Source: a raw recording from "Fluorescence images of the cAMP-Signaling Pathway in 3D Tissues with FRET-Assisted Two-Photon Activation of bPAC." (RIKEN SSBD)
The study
2pabPAC fuses the light-activated adenylyl cyclase bPAC to mTFP1, which absorbs two-photon light and passes the energy to bPAC by FRET, so that cAMP production can be aimed at chosen cells. It is tested in MDCK cysts and mouse liver, with controls lacking 2pabPAC or carrying its Y72L mutant.

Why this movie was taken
It is one of several liver trials with active 2pabPAC. Hepatocytes (in vivo, inferred) carry the PKA sensor Booster-PKA. Left: sensor brightness, grey. Right: smoothed acceptor/donor ratio over the baseline median, shaded by brightness, blue 0.85 to red 1.45 or more; higher means more PKA activity. Three runs of 5 frames, about 30 s apart: baseline, 0-121 s; after local two-photon stimulation, 197-318 s; after whole-field one-photon light (mercury lamp, inferred), 379-499 s. One black frame marks each pause, when light is inferred to have been given; targets, doses and exact times are unknown. Imaging at 1040 nm; mean of 5 central planes 2 µm apart; 0.530 µm/pixel. Motion and bleaching are uncorrected, so the ratio may drift.

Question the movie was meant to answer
Does the PKA sensor ratio change after each kind of light, and if so, where and for how long?

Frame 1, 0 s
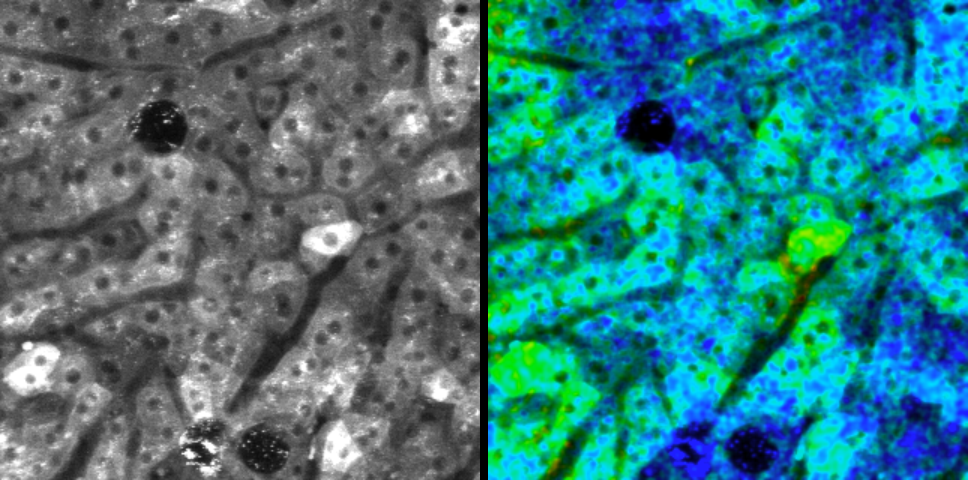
Hepatocytes fill this piece of liver, joined into plates one or two cells wide, with dark sinusoids running between them where blood flows. Many have two nuclei, which appear as dark round holes because Booster-PKA is mostly kept in the cytoplasm. In liver generally, glucagon or adrenergic signals make adenylyl cyclase produce cAMP. This releases active PKA, which drives glycogen breakdown and glucose output until phosphodiesterases and phosphatases reverse the signal. Here 2pabPAC should replace the hormone, making cAMP on command. A local two-photon pulse tests whether PKA activity can be raised in chosen cells, and whether it stays there, since gap junctions between hepatocytes can pass cAMP [PMC3887319]. Whole-field light then tests how much the wider tissue can respond.

The tissue is now at baseline, before either stimulus. Most hepatocytes have a low to middling ratio, with no focus of strong PKA activation. Two very bright cells, one at the tip of a sinusoid and one near the tissue edge, read higher, but other equally bright hepatocytes read no higher than the tissue average. Sensor level alone therefore does not explain the two high cells; resting PKA activity, or the optics, may differ between cells. The high values along sinusoid edges come from weak signal and are unreliable. Three large, round, dark bodies with bright specks are probably hepatocytes lacking sensor, perhaps with autofluorescent granules. Each cell is therefore best compared with itself later.

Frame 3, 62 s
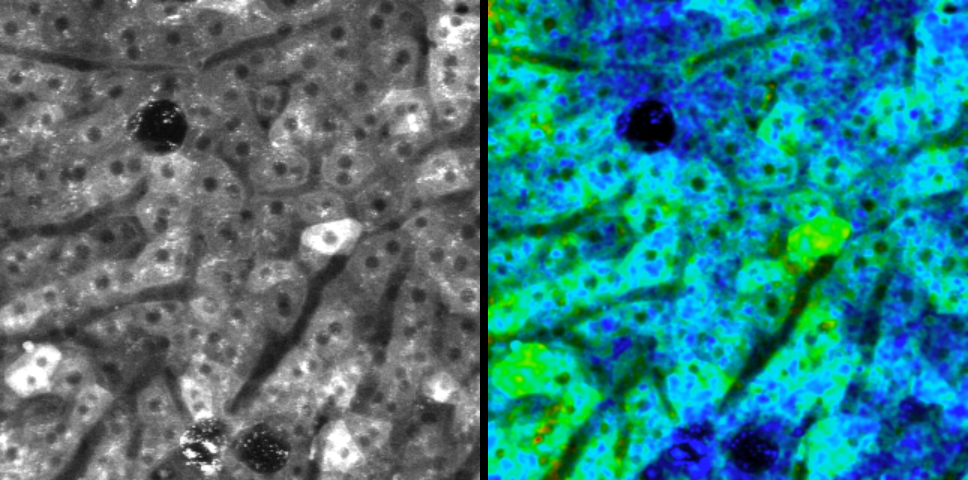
The hepatocytes hold PKA activity steady over this first minute of baseline. Each cell keeps roughly the ratio it started with: the strongly expressing cell at the sinusoid tip and its counterpart near the tissue edge stay high, while the neighbouring plates stay low to middling. The fine mottling inside cells rearranges from frame to frame without building or spreading, so it is probably noise rather than local cAMP bursts.

Steady readings suggest that cAMP production and its breakdown by phosphodiesterases are in balance, as are phosphorylation of the sensor by PKA and its removal by phosphatases. They also suggest that repeated 1040 nm imaging is not noticeably driving 2pabPAC. A constant dark activity could be missed: in neurons, unlit bPAC raises the resting Booster-PKA ratio [PMC8522238]. The lasting differences between cells do not follow sensor level well, since several equally bright cells read low, so real differences in resting PKA activity remain possible.

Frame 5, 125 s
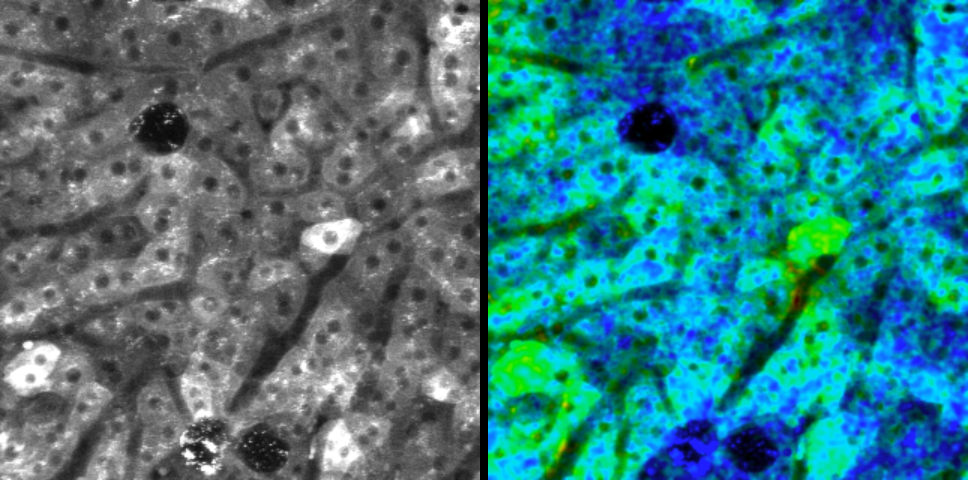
The hepatocytes end the baseline much as they began it, with no PKA response in any cell or plate. The strongly expressing cell at the sinusoid tip and the one near the tissue edge still read highest, the low-ratio plates stay low, and the small differences since 62 s are no larger than the flicker between successive frames. The high ratio now seen along the sinusoid below the bright cell lies where there is almost no sensor signal, so it is not evidence of PKA activation.

Two minutes of stable readings strengthen the case that cAMP turnover and sensor phosphorylation are near balance, and that 1040 nm imaging alone is not noticeably activating 2pabPAC. They do not show that every cell carries 2pabPAC or can respond. This is the reference for the local two-photon pulse: a real response should rise above this flicker across a cell's cytoplasm and persist over several frames.

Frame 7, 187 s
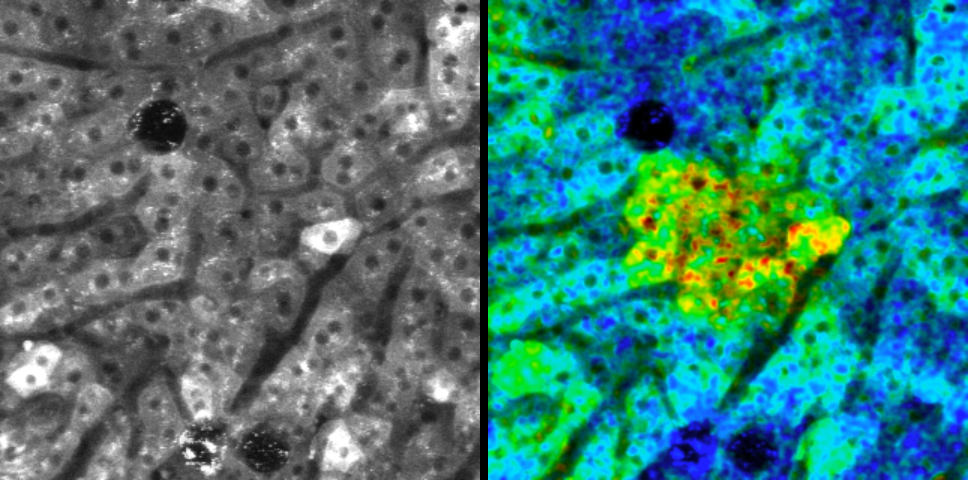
A compact group of roughly ten or more hepatocytes, about 110-120 µm across, has switched on PKA across the pause, while the rest of the tissue keeps its baseline ratio. This fits local two-photon light driving 2pabPAC to make cAMP, which releases active PKA to phosphorylate the sensor. The rise fills the cytoplasm of cells between the round dark body and the sinusoid tip. It is largest in the middle, about 0.2-0.3 above each cell's baseline. The strongly expressing tip cell gains about 0.12, whereas its counterpart near the tissue edge does not change, so high expression alone cannot explain the jump.

On the side away from the tip the edge is abrupt, falling to nothing within about 6 µm, in places along sinusoids and in others between hepatocytes of the same plate. Toward the tip it is graded: the tip cell and its nearest neighbours gain only about a third to a half as much. Weaker light there or cAMP passing through gap junctions could each give this shoulder, so the group may include cells that were not targeted. In a companion trial named for three target cells, far more than three responded. Onset fell within the pause, so its speed is unknown. Sensor brightness and cell shape barely change, arguing against gross damage. The companion control lacking 2pabPAC shows no such patch, arguing against a light-induced sensor artefact; Y72L instead tests whether the mTFP1 antenna is needed.

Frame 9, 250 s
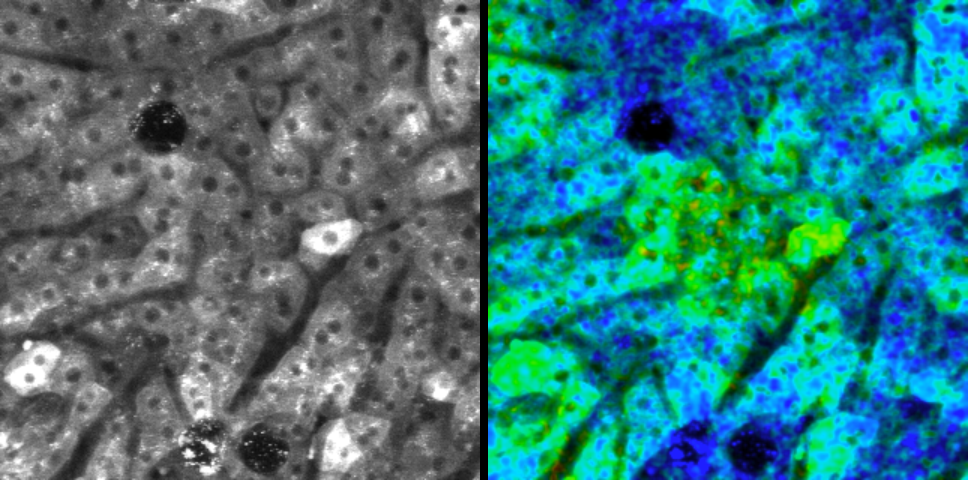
The activated hepatocytes are already switching PKA signalling back down. The ratio falls throughout the group by 218 s, and by 250 s about half of the rise in its middle is gone. The weakly raised cells on the tip side reset first: the tip cell still reads high, but only because its own baseline is high, and it is now almost back there. One cell in the column below the round dark body is also close to rest, whereas cells in the middle keep roughly half their rise.

The group therefore shrinks from its weaker side as it fades, while its opposite edge stays put, and no ring of neighbours rises as it dims. Local shut-off accounts well for this, though cAMP leaking outward could help drain the margin if spread too dilute to activate PKA there. In other work bPAC turns off with a time constant of about 10 s in darkness [PMC8522238]; phosphodiesterases then probably clear cAMP while phosphatases reset the sensor. The sensor therefore reports the combined decay, not bPAC's alone. Unstimulated cells change far less, so tissue-wide drift cannot explain it, and reversal argues against permanent sensor damage.

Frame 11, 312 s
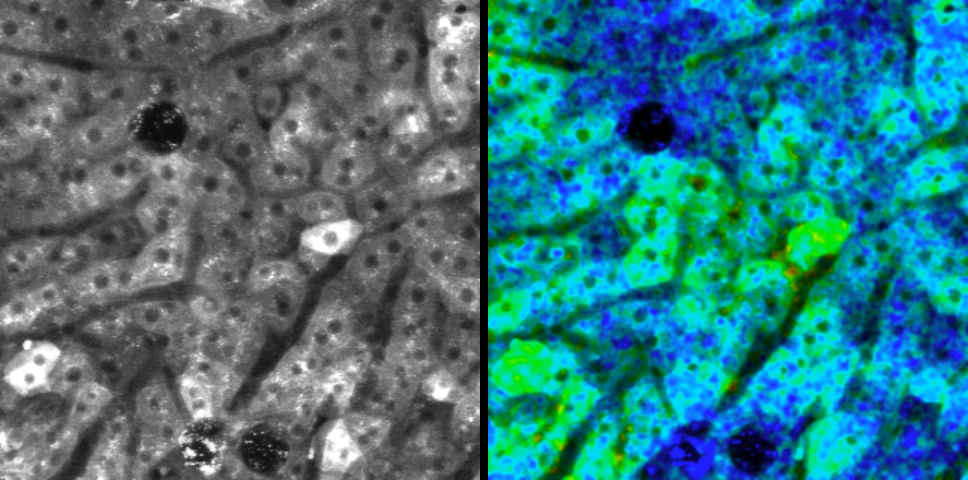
The activated hepatocytes have lost most of their PKA response within about two minutes of first being seen on, though they have not fully reset. The cells in the middle of the group fall further, with the larger drop by 281 s and a smaller one by 312 s, leaving a patchy remnant of about a quarter of their rise. The column below the round dark body declines less because it had less left to lose, and it stays below the middle. The tip cell and the other weakly raised cells beside it are at or just under their own baselines, so their response is over.

A slowing fall is what one expects once bPAC is off and phosphodiesterases and phosphatases return the sensor to rest; which step sets the pace cannot be told here. Still no surrounding cells rise; those next to the group read about 0.02 below their baseline, within what slow drift could give. PKA activation therefore stayed local and transient. High values along the sinusoid beside the tip cell come from weak signal. The coming whole-field light can test whether these neighbours stayed quiet because they were not illuminated or because they cannot respond.

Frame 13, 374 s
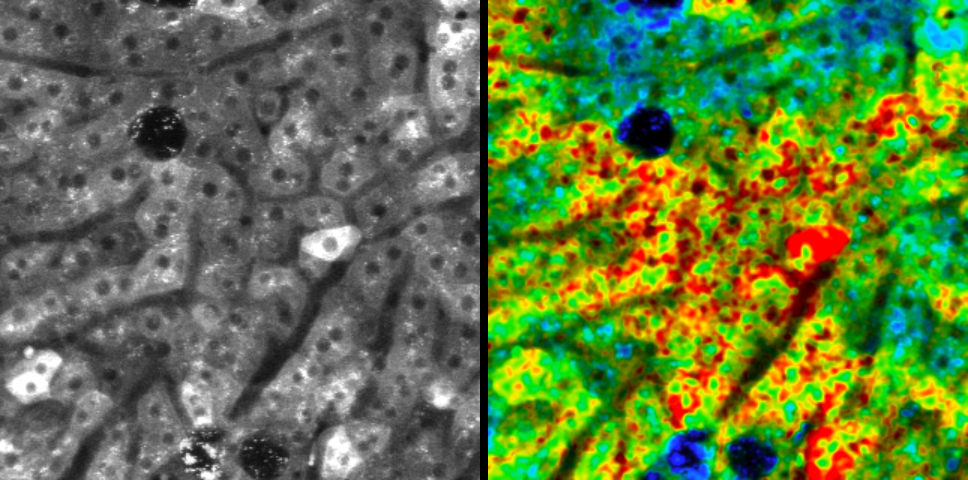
Hepatocytes across most of the tissue have now switched on PKA, as expected if whole-field light drives 2pabPAC to make cAMP in many cells at once. Plates that stayed quiet after the local pulse now rise well above their own baseline, including those below the tip cell and beside the lower round dark bodies. Many of these neighbours can therefore respond, so their earlier silence probably reflects lack of effective illumination. The formerly activated group rises again, to more than after the local pulse and about as much as its immediate neighbours, so its decline was not lasting loss of responsiveness.

The response is uneven. The plate above the upper round dark body and a sensor-rich cell near the upper edge gain only about half the typical rise, as does the tip cell's counterpart, while other equally bright cells rise strongly. Unequal 2pabPAC, light dose or cAMP breakdown could explain this. Sensor brightness is largely preserved. In the companion control lacking 2pabPAC the same kind of light raises the ratio by only about 0.03, against about 0.25 here, so a sensor artefact cannot explain most of the rise. The Y72L mutant does respond to whole-field light, as expected if blue light reaches bPAC directly without the mTFP1 antenna. The highest readings, chiefly in the tip cell, reach the scale's ceiling and hide true peaks.

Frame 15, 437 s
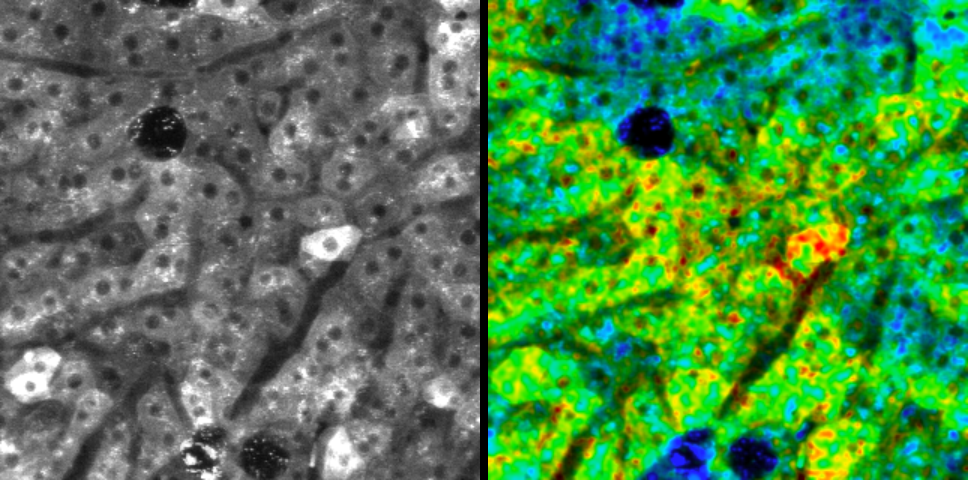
Hepatocytes across the tissue are now switching PKA back down, as the locally activated group did after its pulse, but more slowly. Most plates fall modestly by 405 s and further by 437 s, losing about a third of their rise; the middle of the local group had lost about half over the same span. Many cells, especially between the upper round dark body and the tip cell, remain well above their baseline. The tip cell sits near the scale's ceiling through 405 s and is clearly below it only by 437 s, so its early decline may be hidden.

Because most neighbours were activated too, dilution of cAMP into quiet cells is a poor explanation for such a widespread fall. More likely, bPAC has turned off, phosphodiesterases are clearing cAMP within each cell and phosphatases are resetting the sensor. The weakly responding plate above the dark body falls by a similar fraction of its own smaller rise, so its slight decline is the same recovery on a smaller scale, not a measure of drift. In the companion control lacking 2pabPAC the ratio hardly moves over this span. Sensor brightness and cell outlines hold, arguing against gross damage.

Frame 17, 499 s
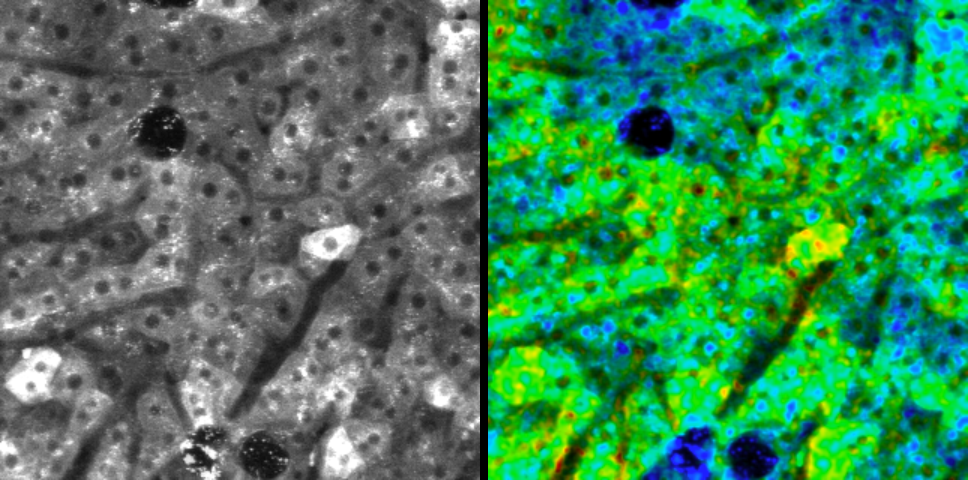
The hepatocytes have lost just over half of their whole-field PKA response by the last frame, about two minutes after it was first seen. The plates between the upper round dark body and the tip cell drop clearly by 468 s and again by 499 s, to low or middling ratios. The tip cell falls too, but still reads highest. Most cells remain about 0.1 above rest, roughly two fifths of their rise. That exceeds the 0.02-0.03 lasting offset this light leaves in the companion control lacking 2pabPAC. The recording ends before full recovery.

The local response faded faster: its middle kept only about a quarter of its rise over the same span, and its margin none. Size of the rise alone does not explain this, because the weakly responding upper plate, with a rise like that of the local margin, still keeps about two fifths. A stronger or later light dose could prolong the whole-field response. Alternatively, quiet neighbours may have drained cAMP from the small group, a sink largely missing when most of the tissue is activated. Degradation by phosphodiesterases and sensor dephosphorylation within each cell probably drive the rest of the fall in both cases. Unknown light times and doses prevent a true rate comparison. Both stimuli thus gave reversible responses, local then widespread.

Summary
Hepatocytes normally raise cAMP when hormones activate adenylyl cyclase; PKA then drives glucose output until phosphodiesterases and phosphatases reverse the signal. Here 2pabPAC should replace the hormone, and Booster-PKA reports the balance between PKA and phosphatase activity.

From 0 to 125 s the cells held steady ratios, so imaging alone caused no noticeable activation. By 187 s, after the local pulse, a compact group of roughly ten or more hepatocytes, about 110-120 µm across, had switched on PKA. By 250 s its middle had lost about half the rise and its weaker cells around the sinusoid tip were almost at rest; by 312 s a patchy remnant of about a quarter was left in the middle, with no rising ring of neighbours. By 374 s, after whole-field light, PKA rose across most of the tissue, including previously quiet cells, but only about half as much in a plate above the upper round dark body. The response lost about a third by 437 s and just over half by 499 s, leaving most cells above baseline. Probably bPAC shut off, phosphodiesterases cleared cAMP and phosphatases reset the sensor. Sensor brightness and cell outlines largely held, arguing against gross damage.

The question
Yes, the ratio changes after each kind of light. Local two-photon light raised it by about 0.2-0.3 in most cells between the upper round dark body and the sinusoid tip (187 s against 125 s), less in those nearest the tip; most of the rise was gone within about two minutes (312 s). Whole-field light raised it by about 0.25 across most plates (374 s); about two fifths of that remained at 499 s. Frame-label times differ from the recorded run times by up to 10 s (187 s is 197 s after the start), which does not alter these intervals.

The movie answers "whether" and "where" clearly, but "how long" only partly: onsets fall within the pauses, the brightest whole-field peaks are capped, and recording stops before recovery. One companion trial of each control helps with the cause. Without 2pabPAC, local light gives no patch and whole-field light only about 0.03, so sensor artefact explains little. Y72L shows at most a faint local rise but a strong whole-field one, as expected if mTFP1 is needed for two-photon drive while blue light reaches bPAC directly. No movie here measures cAMP itself.

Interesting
1. The locally activated group has a sharp edge on one side, even between hepatocytes of one plate, but a graded shoulder toward the sinusoid tip. Phosphodiesterases may confine cAMP, or leaked cAMP may stay below PKA's threshold; the shoulder may be leakage or weaker light. The pattern is clear, the cause uncertain. Repeat the pulse with phosphodiesterase or gap-junction inhibitors, using a cAMP sensor and faster imaging.

2. The same hepatocytes reset faster after the local pulse than after whole-field light: the middle of the group kept about a quarter against two fifths of its rise over two minutes. Quiet neighbours may drain a small activated group, or the whole-field dose may simply have been larger or nearer in time. The difference is measured, the sink is a guess. Give equal, timed doses to small and large groups of cells.

3. Whole-field responses do not follow sensor level. The tip cell reaches the ceiling at 374 s and other bright cells rise strongly, while its equally bright counterpart near the tissue edge, a bright cell near the upper edge and the plate above the dark body rise about half as much as most cells. Less 2pabPAC, less light, or zonal differences in cAMP breakdown or PKA could explain it; zonation is speculative. Map mTFP1 and the lamp profile, apply glucagon or forskolin, then stain for glutamine synthetase and E-cadherin.

